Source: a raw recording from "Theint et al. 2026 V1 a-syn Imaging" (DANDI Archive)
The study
The authors inject primary visual cortex (V1) of Thy1-jRGECO1a mice with alpha-synuclein pre-formed fibrils, which seed aggregates like those in Lewy body dementias, or with a control solution. They image the awake mice through a cranial window over the following months to ask how cortical alpha-synuclein pathology affects spontaneous and visually evoked activity.

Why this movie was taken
It is one of many recordings in the collection, not chosen for what it shows, and may be uneventful. Mouse 901, awake and head-fixed, faces a black screen 3 months after injection; whether it received fibrils or control is not stated. Two-photon imaging of upper-layer V1. jRGECO1a is a red calcium indicator that brightens in neurons and their processes when they fire; it does not report aggregates. Left: fluorescence. Right: dF/F from 0% (black) to +60% (white) against each pixel's 30th percentile in this clip; faint flickering grain is photon noise. The clip is a 59.6 s excerpt: 150 frames, 0.4 s apart, each averaging 4 raw frames (10 Hz). Pixels 1.1 µm. Frames were rigidly aligned and smoothed; motion in depth remains and bleaching is uncorrected. The picture may be rotated or mirrored.

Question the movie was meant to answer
What spontaneous calcium activity, if any, occurs in this field of V1 without a visual stimulus, where and when?

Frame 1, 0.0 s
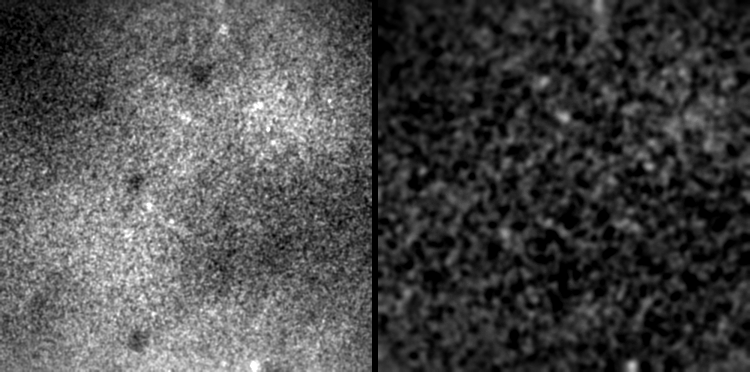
The tissue is upper-layer visual cortex in an awake mouse, where pyramidal neurons send dendrites and axons through a dense, shared neuropil. In Thy1 lines the indicator is carried mainly by excitatory projection neurons. When such a cell spikes, voltage-gated channels admit calcium, jRGECO1a binds it and brightens within tens of milliseconds, then fades as calcium is cleared. In layer 2/3 cell bodies of four Thy1-jRGECO1a lines the signal halves in about 0.11–0.18 s (PMC6181368), so one short burst can come and go within one or two of these frames. With only a black screen in view, firing should come mostly from recurrent cortical input, thalamic drive and arousal or movement. Aggregates are not reported, and the treatment is unknown.

At this moment the neuropil carries a modest signal shared across the field, roughly 8% above its own baseline. Its glow is diffuse and uneven, and few cell bodies stand out from it. Dark round gaps are probably vessels in cross-section or unlabelled somata, and the broad dim areas may lie beneath surface vessels. A compact structure cut by the lower edge is bright and clearly above its baseline, so it is probably an active cell body. A faint streak at the opposite edge and two small spots in the upper-middle tissue are also raised, but one frame cannot separate weak transients from noise.

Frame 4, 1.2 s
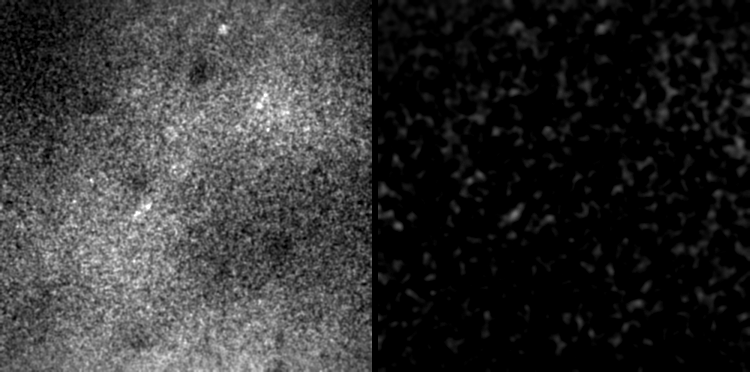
The neuropil loses a small, shared signal over this second. Its dF/F averages about 9% through 0.4 s, then falls to 5% at 0.8 s and about 1% at 1.2 s. Calcium clearing after weak synchronous input to many dendrites and axons would fit this pace, because the indicator itself fades faster than this and can follow the waning input.

The structure at the lower edge fades in step, from bright at 0.0 s through 0.4 and 0.8 s to near its surroundings by 1.2 s. A decline over about a second suits a cell that keeps firing at a falling rate. The round gap beside it dims in contrast no more than photon noise allows, so nothing here requires a shift in focus.

Near the middle of the tissue, two points stand side by side. One is a small, persistent bright point with no clear dF/F, probably resting fluorescence; jRGECO1a is known to accumulate in lysosomes in these mice (PMC6181368). Its neighbour, roughly 15 µm away toward the lower tissue, gains a slight dF/F at 0.8–1.2 s and may be a weakly active cell or process.

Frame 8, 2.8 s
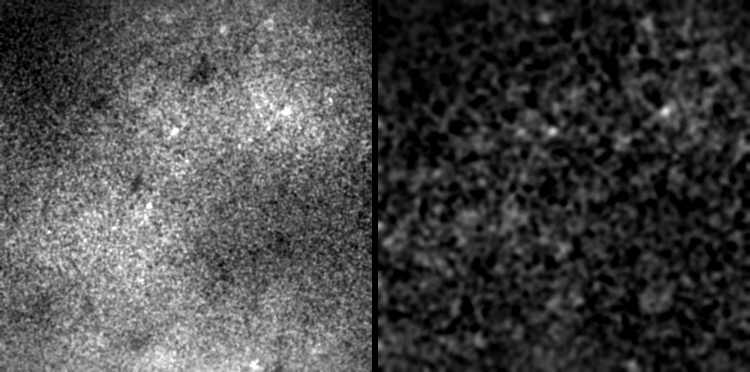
The neuropil is now gaining a shared signal: dF/F averages about 1% at 1.6 s, then climbs through 4% at 2.0 and 2.4 s to about 8% by 2.8 s. A graded rise over about a second fits calcium building up in many dendrites and axons under growing synchronous input, perhaps from an arousal change, though behaviour is not shown. The persistent point in mid-tissue stays visible, so the rise shows no sign of a focus change, although movement in depth cannot be excluded.

The dimmer neighbour of that point flares at 2.0 s and is mostly gone by 2.4–2.8 s. Its active patch is about 9 µm across, the size of a small cell body, and it had been slightly raised since 0.8 s, so a weakly firing neuron that then gave a short burst is probable. The cell cut by the lower edge brightens again by 2.8 s, which would be a second episode of calcium entry.

At 2.8 s two other small spots brighten in the upper half, each seen only once so far. A faint rounded patch in the lower tissue could be a weakly active soma, but one frame cannot establish that.

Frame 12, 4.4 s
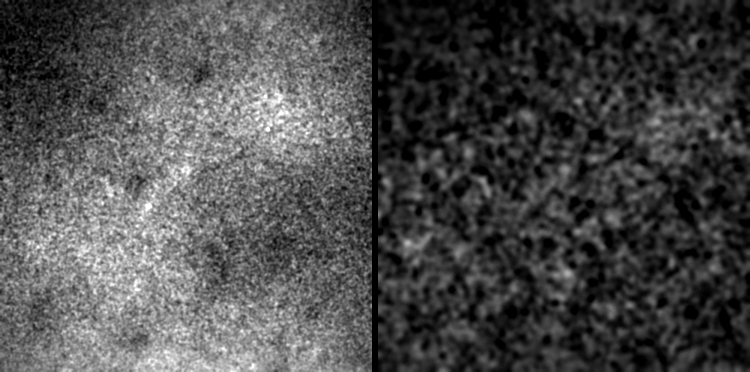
The neuropil loses and regains its shared signal within 1.6 s. Its dF/F drops to about 6% at 3.2 s, falls to near baseline almost everywhere at 3.6 s, then climbs through 4.0 s to about 9% at 4.4 s. The fall is compatible with calcium clearing after weak synchronous input, and the rebound with a second bout. A simple change in overall brightness fits poorly, because across the recording the dark gaps change proportionally less than the neuropil around them. Movement in depth is not excluded, but the mid-tissue resting point stays visible throughout.

The rise at 4.4 s is less even, strongest across the central tissue, toward the bright upper neuropil and in a lower patch on the opposite side, so some local activity is possible.

The lower-edge cell falls back by 3.2 s, as expected after a short burst. The two small spots of 2.8 s are gone by then, and so is the faint rounded patch. Each lasted one frame, so they could be single brief transients or noise.

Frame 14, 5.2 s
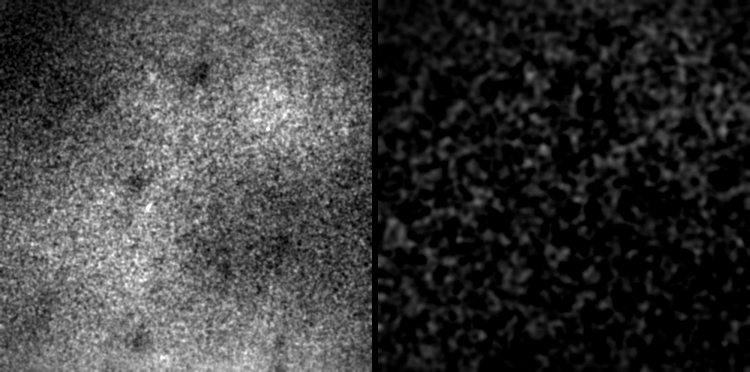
The neuropil's shared signal peaks at 4.8 s, near 13% dF/F, one of the highest levels of this recording so far, then falls to about 4% by 5.2 s. The peak is uneven: dF/F is strongest in the upper tissue and the central band, and weaker in the lowest tissue. Synchronous input to the dendrites and axons there could produce this. In layer 2/3 of V1, neuropil signals are known to be coherent over at least 200 µm (PMC5519560), so a rise shared by the whole field is plausible.

The drop removes about 70% of the signal in one 0.4 s step. With the indicator halving in under 0.2 s in Thy1-jRGECO1a layer 2/3 cells (PMC6181368), that is an ordinary fall if the synchronous input simply stops. Movement in depth is therefore not needed to explain it, and the mid-tissue resting point remains visible across the step.

A small spot above the centre flares only at 4.8 s. A single-frame flare is compatible with a brief burst, but one sample at the height of the shared signal is weak evidence.

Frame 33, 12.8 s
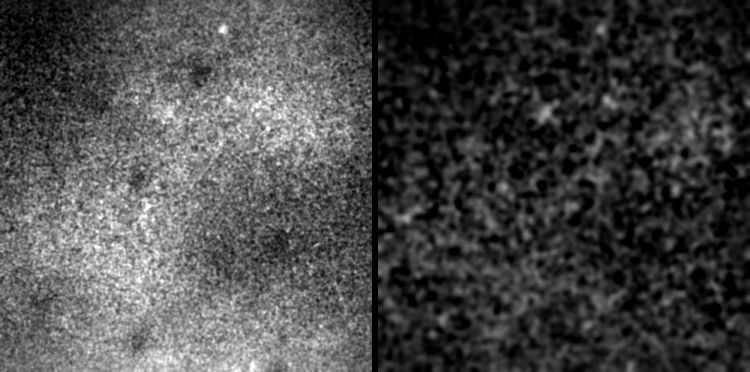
Individual structures now show activity separate from the neuropil's shared signal. A filled disc about 9 µm across near the upper edge, the size of a small cell body, is bright from 6.4 to 8.0 s and dims by 8.4 s. It is faint through about 10.4 s, then brightens again over 12.4–12.8 s. The indicator would fade far sooner after one burst, so a first bright spell of nearly two seconds suggests repeated spikes. The disc is always faintly visible, so some of its light is resting fluorescence. Smaller resting points elsewhere do not vary with it, which favours calcium over drift in depth, although drift is not excluded.

A second cell-body-sized site, in the bright upper neuropil, flares at 11.2 s, persists at 11.6 s and is gone by 12.0 s. This is a good match for a short burst in a neuron. A patch in the upper-middle tissue rises only at 12.8 s and stays tentative.

The neuropil falls to near baseline at 5.6 s, holds mostly around 4–6% with a dip to 2% near 10 s, and reaches about 8% at 12.8 s, probably under changing synchronous input.

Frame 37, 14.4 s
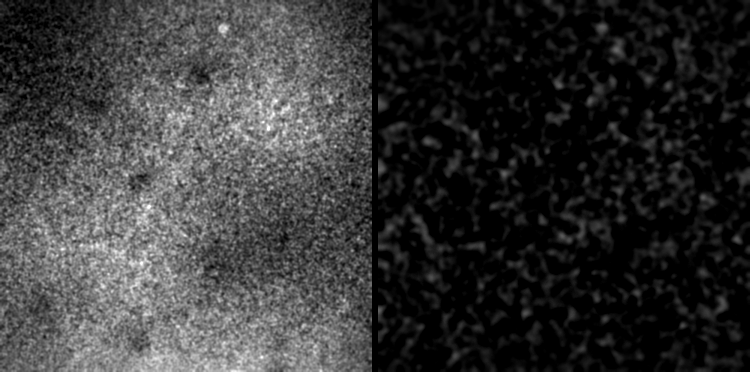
The neuropil's shared signal peaks at 13.2 s near 10% dF/F, most strongly toward the bright upper tissue, then declines through 7% and 4% to about 2.5% at 14.4 s. This takes longer than the indicator's own fading, so synchronous input probably wanes over the second instead of stopping at once. The dark gaps vary from frame to frame no more than photon noise would make them, so they give no evidence of movement.

The disc near the upper edge fades over 13.2–14.0 s and returns in one step at 14.4 s, while the neuropil is low. Its brightness therefore does not follow the shared signal, and recurrent firing of a single cell is the simpler reading, though its dF/F at 14.4 s is modest.

The upper-middle patch is gone by 13.2 s, and another spot in the lower tissue flares only at 13.6 s. Such one-frame flares can be brief bursts, but without a second frame neither establishes firing.

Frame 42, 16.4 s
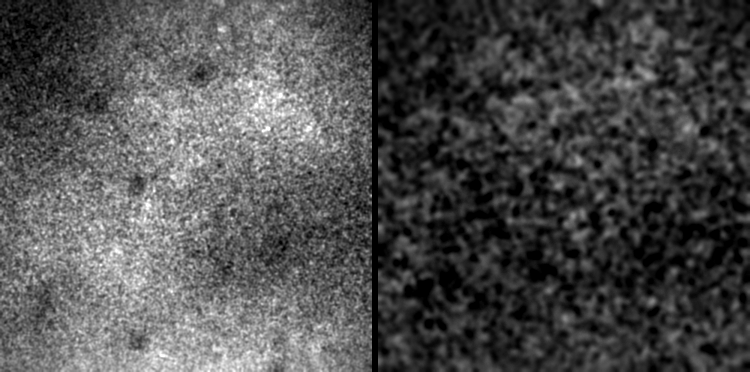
A neuron near the lower edge probably fires a burst here, giving the clearest local signal so far. A structure about 10 µm across, the size of a cell body, is absent at 14.8 s, bright at 15.2 s, has its clearest dF/F at 15.6 s and leaves only a dim trace at 16.0 s. It lies about 40 µm from the cell cut by the lower edge at the start, so it is a different cell. The loss of most of its signal within 0.4 s is normal for Thy1-jRGECO1a, whose signal halves in under 0.2 s in layer 2/3 cells (PMC6181368), and the two bright frames suggest several spikes.

A small site at the upper edge also rises at 15.6 s and may be another active cell. The upper-edge disc dims at 15.2–15.6 s and recovers at 16.0 s, but two cells changing in opposite directions once is not evidence of a shifting focal plane.

The neuropil stays at 3–5% through 16.0 s, then gains a broad signal of about 10% at 16.4 s, strongest in the upper tissue. The indicator rises fast enough for this to be synchronous input to dendrites and axons.

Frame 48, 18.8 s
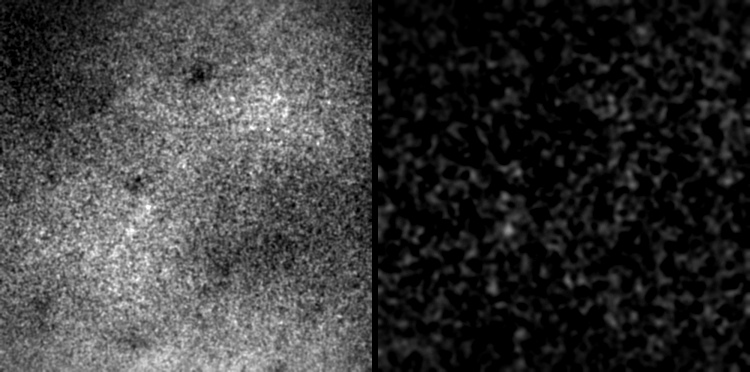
A small group of neighbouring sites in the bright upper neuropil becomes active one after another. At 16.8 s a site at its upper margin flares. At 17.2 s the site that flared at 11.2–11.6 s brightens again, still present at 17.6 s with a second point about 18 µm below it. By 18.0–18.4 s the signal has moved to another neighbour, roughly 15 µm away on the other side. The active patches are about 9–12 µm across, so these are probably several small cell bodies firing short bursts in turn, or parts of cells just out of the plane. Each lasts only one or two frames, as the fast indicator should.

A separate cell-body-sized site at the upper edge gives a stronger transient, absent at 17.6 s, bright at 18.0 s and weaker at 18.4 s. A spot in the mid-tissue rises only at 18.8 s, about 30 µm from the persistent resting point. The upper-edge disc is at its dimmest over these seconds.

The neuropil falls from 10% at 16.4 s to about 6%, recovers to 8% at 17.6 s and drops to 3% at 18.8 s, as calcium would when weak shared input comes and goes.

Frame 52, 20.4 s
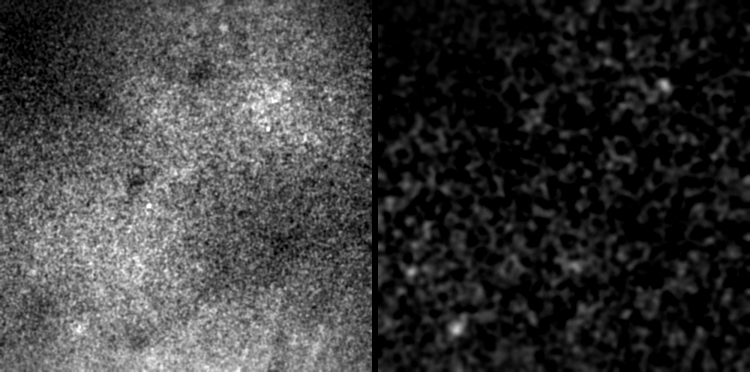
A neuron in the bright upper neuropil now gives the strongest local signal so far, probably a burst of spikes. It sits at the site that flared at 11.2–11.6 and 17.2–17.6 s, so the same cell is probably active for a third time. It is absent at 19.2 s, reaches at least 60% dF/F at 19.6 s, stays bright at 20.0 s and is gone by 20.4 s. The neighbour about 15 µm away, already raised at 18.0–18.4 s, is strongest at 20.0 s and outlasts it at 20.4 s. Both patches are about cell-body size, so two adjacent cells with overlapping input are more likely than two boutons. Parts of one larger dendrite are less likely but possible.

Near the lower edge, another cell-body-sized patch appears at 20.0 s and persists at 20.4 s, a further probable active neuron.

The neuropil's shared signal rises from about 6% at 19.2 s to a broad 11% at 19.6 s, strongest in the lower tissue opposite this cell, then falls to about 4% by 20.4 s. The bursts may therefore accompany network input, although the strongest neuropil rise is elsewhere.

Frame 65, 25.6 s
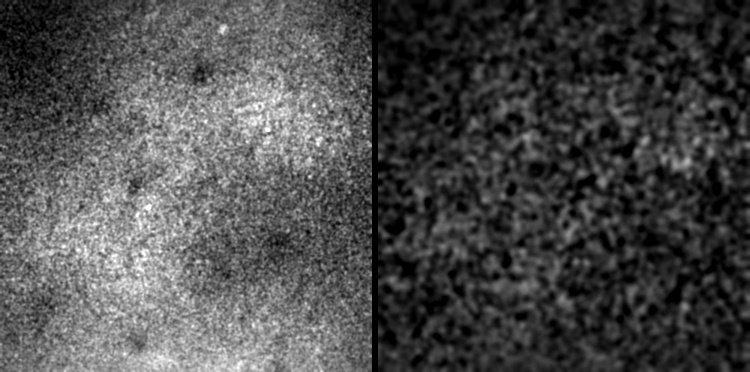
Individual cells fire sparsely and at scattered places. The lower-edge patch of 20.0 s lasts until 20.8 s, when another cell nearby flares for one frame. At 21.2 s two sites near the upper edge light up together with one in the lower tissue. The first upper-edge site is strongest then and weak by 21.6 s. The second peaks at 21.6 s at about twice its surroundings, dips, and stays raised to about 23.2 s, which outlasts the fast indicator and suggests several bursts. A site at the margin of the bright upper neuropil rises over 21.6–22.4 s and is gone by 22.8 s. At 22.4 and again at 23.2 s the lower-edge cell of 15.2 s fires, and at 24.0 s two sites rise in the lower tissue. The measured patches are about 9–12 µm across, as cell bodies would be.

The upper-edge disc is bright at 21.6–22.8 s and at 25.2–25.6 s. It shines together with its neighbours at 21.6 s, so it does not trade places with them.

The neuropil's shared signal is about 6% at 21.2 s, 7% at 24.0 s, collapses to 1% at 24.4 s and returns to 9% at 25.6 s, probably reflecting weak network input.

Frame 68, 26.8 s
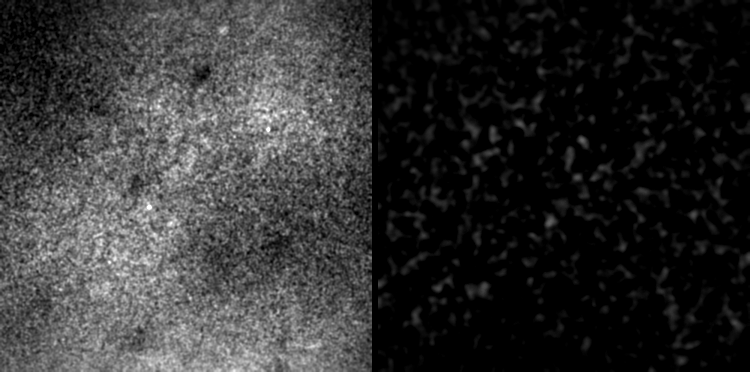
The neuropil loses its shared signal in stages, from about 9% dF/F at 25.6 s to 4% at 26.0 s, holding there at 26.4 s and reaching 1% at 26.8 s. The first half of the fall happens in one step, which the fast indicator allows if synchronous input stops abruptly. The plateau before the final loss suggests that some input continued for a few hundred milliseconds. The gaps and the mid-tissue resting point do not change beyond noise meanwhile, so the fall needs no change of focus.

The upper-edge disc dims through 26.0 s, nearly merges with its surroundings at 26.4 s and recovers at 26.8 s when the neuropil is lowest. Its changes are again its own, as in a cell firing independently of the shared input.

Small sites brighten as the shared signal falls: a few points beside the bright upper neuropil at 26.0 s, then a short streak below it and a cluster in the mid-tissue at 26.4 s. All have faded by the next frame and are weak, so brief firing there is only a guess.

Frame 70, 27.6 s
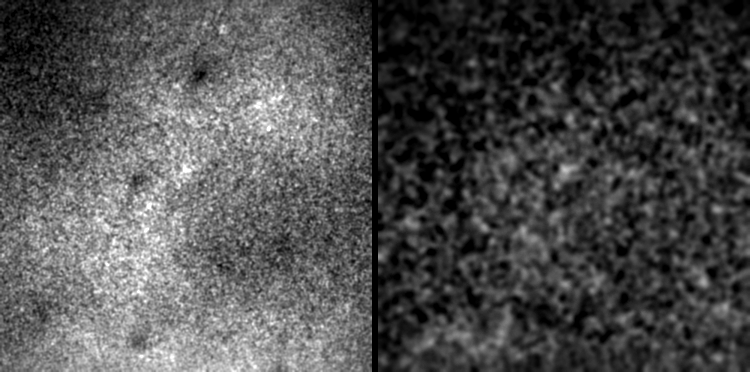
The neuropil regains a shared signal in two steps, from about 1% dF/F at 26.8 s to 4.5% at 27.2 s and 10% at 27.6 s. A build-up over about 0.8 s fits calcium accumulating in many dendrites and axons under growing synchronous input. This rise is about twice as large in the central and lower tissue (11–14%) as toward the upper edge (6–7%), which argues against a purely uniform change in signal and suggests input weighted toward part of the field. A tilt of the focal plane could in principle do the same, but the gaps and the resting point show no change beyond noise.

The upper-edge disc is bright at 27.2 s, before the neuropil peaks, and dimmer at 27.6 s, so it again fires out of step with the shared signal. Two small sites in the lower tissue, one near the edge, show raised dF/F at 27.2 s only; the one near the edge is clear enough to be a brief burst, the other is weaker. A small central patch then stands out at 27.6 s, possibly a locally active cell.

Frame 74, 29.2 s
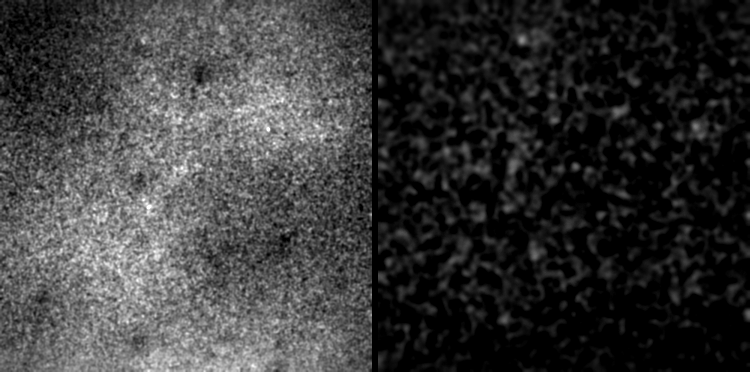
A neuron in the lower-middle tissue gives one of the clearest calcium transients so far. Its site, about 55 µm below the persistent resting point, is about 10 µm across, the size of a cell body. It is absent at 27.6 s, abruptly bright at 28.0 s, slightly weaker at 28.4 s, and still about 60% of its peak contrast at 28.8 and 29.2 s. In Thy1-jRGECO1a layer 2/3 cells the signal halves in under 0.2 s (PMC6181368), so a signal lasting over a second means that calcium kept entering, probably through a train of spikes. The resting point stays visible without raised dF/F, which makes drift through focus unlikely.

A second cell-body-sized site, farther down, flares at 28.4 s and is gone by the next frame, as a single short burst would. The central patch from 27.6 s tightens to a point at 28.0 s and is lost by 28.4 s, so local firing there remains tentative.

The neuropil's shared signal falls to about 6% by 28.4 s, recovers slightly, then reaches 3% at 29.2 s, lowest in the lower tissue, as if the earlier regional input had ended.

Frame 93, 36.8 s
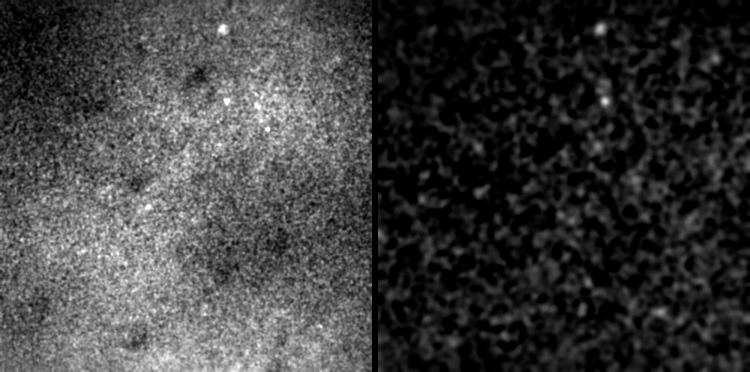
Several neurons fire in this interval, some of them together. At 30.0 s the upper-edge disc and the lower-edge cell of 15.2 s brighten in the same frame. At 30.8 s a site in the lower tissue flares, and at 32.4 s one above the resting point and others below it. The main event comes at 33.6–34.4 s. A cell at one side of the upper-middle tissue rises at 33.6 s, peaks at 34.0 s and fades, while weaker patches beside it, the upper-edge disc and the lower-edge cell are raised at 34.0 s. This looks like a small coordinated burst. The cell cut by the lower edge, active at the start of the recording, then fires from 34.8 to 36.4 s with its peak at 35.2 s, when the neuropil is low.

The upper-edge disc stays bright through most of 35.2–36.8 s. That outlasts any single transient, so it is probably firing repeatedly, though slow drift is not excluded. A site in the upper neuropil flares at 36.8 s with its decay unseen.

The neuropil's shared signal nearly vanishes at 31.2 s, peaks near 9% at 32.4 s, reaches about 8% again at 34.4 s and is 2% at 35.6 s. The cells therefore do not simply follow it.

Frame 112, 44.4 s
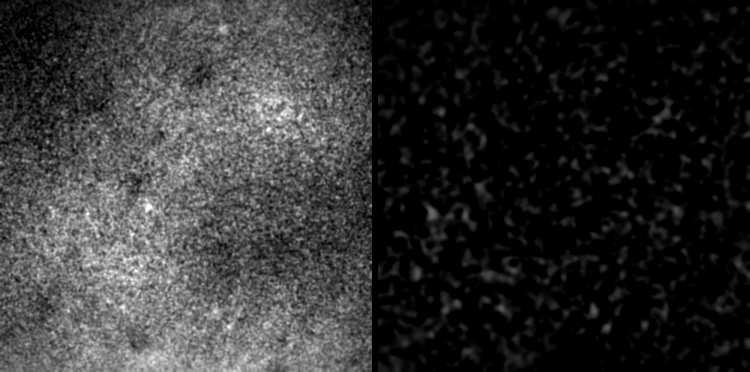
Cells in the lower tissue fire here, several at sites already seen active. At 37.2 s three lower sites flare together while the upper-edge disc is bright. One of them was active at 21.2 s and another at 24.0 s. The cell that flared at 28.4 s does so again at 38.4 s, and the one of 20.8 s again at 40.0 s. At 42.4 s a site at the margin of the dim area rises and fades over about a second, with a second one farther out. Return to the same cell-body-sized places, each time for one or a few frames, is what sparsely firing neurons would produce.

The upper-edge disc stays active through most of the interval, bright from 38.4 to 41.6 s, dimmer at 42.4 s, bright again at 43.6 s and fading by 44.4 s. It shines at 40.8 s while the neuropil is at 1%. This fits a cell with its own prolonged drive; slow drift is less likely, since smaller resting points do not change with it.

A compact patch in the broad dim area rises at 43.2 s and is gone by 44.0 s, after only a weak rise near 38 s, where the low baseline exaggerates dF/F. The neuropil is near 7% at 39.6 s, 1% at 40.4–40.8 s, 6% at 43.2 s and 1% at 44.4 s.

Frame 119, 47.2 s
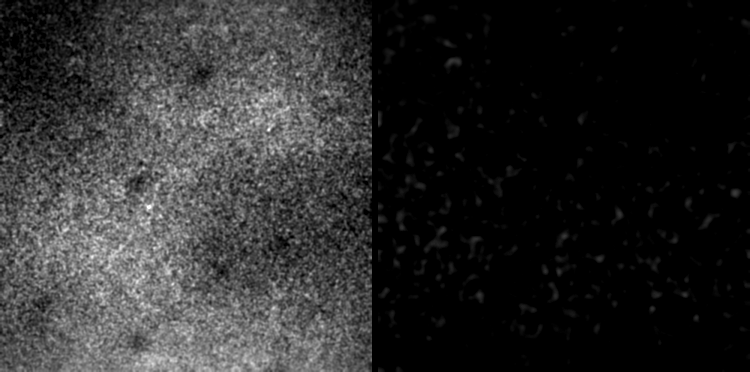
The neuropil's shared signal makes two short excursions here. Its dF/F is about 1% at 44.8 s, rises to 5% in one step at 45.2 s, mainly in the tissue around the active cell described below and above it, subsides to 2% by 46.4 s, returns to 6% at 46.8 s and collapses below 1% at 47.2 s. Such a collapse within 0.4 s is within reach of the fast indicator in Thy1-jRGECO1a mice, so synchronous input that starts and stops abruptly can explain both excursions. The gaps look no sharper at the two lows than noise would make them, so nothing points to a returning focal plane, although movement is not excluded.

A neuron in the lower tissue probably fires at 45.2 s. Its site, about 9 µm across, flares in one step, keeps a part of its signal at 45.6 s and is lost by 46.0 s, as a short burst should. A diffuse patch around it is raised at 45.6 s and again at 46.8 s, perhaps local neuropil that shares its input.

The upper-edge disc is dim in this interval, with only a slight recovery at 45.2 s; its long active period has ended.

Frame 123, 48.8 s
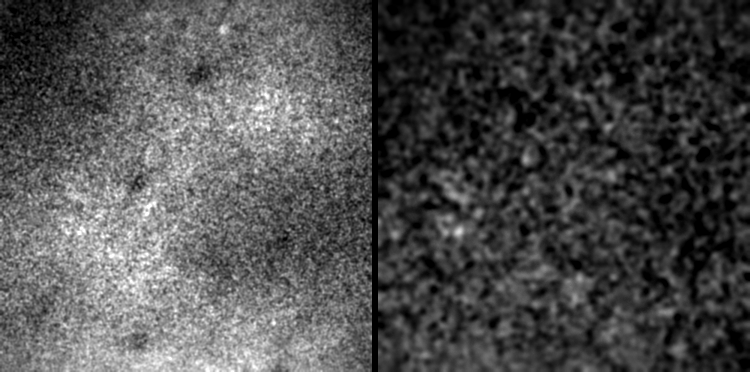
The neuropil makes its largest single jump here, from below 1% dF/F at 47.2 s to about 12% at 47.6 s, drops to 3% at 48.0 s, then rebuilds through 6% to 10% at 48.8 s. The first rise covers the whole field and is somewhat stronger in the lower tissue. It rises and falls as fast as the frames can show, which fits a brief synchronous volley reaching many dendrites and axons. The second, slower rise is weighted to the lower and central tissue and fits input that builds over about a second. Movement in depth is not excluded, but the resting points keep their contrast through these swings.

Within the second rise, a site in the bright lower neuropil, about 10 µm across, shows a hint of dF/F at 48.4 s and a brighter core at 48.8 s. It may be a weakly active cell riding on the shared signal. At 48.8 s a small oval in the tissue above the resting point and a diffuse rounded patch in the lower tissue also rise, each possibly a weakly active soma caught once.

The upper-edge disc is moderately bright from 48.0 s without clear dF/F, close to its resting level.

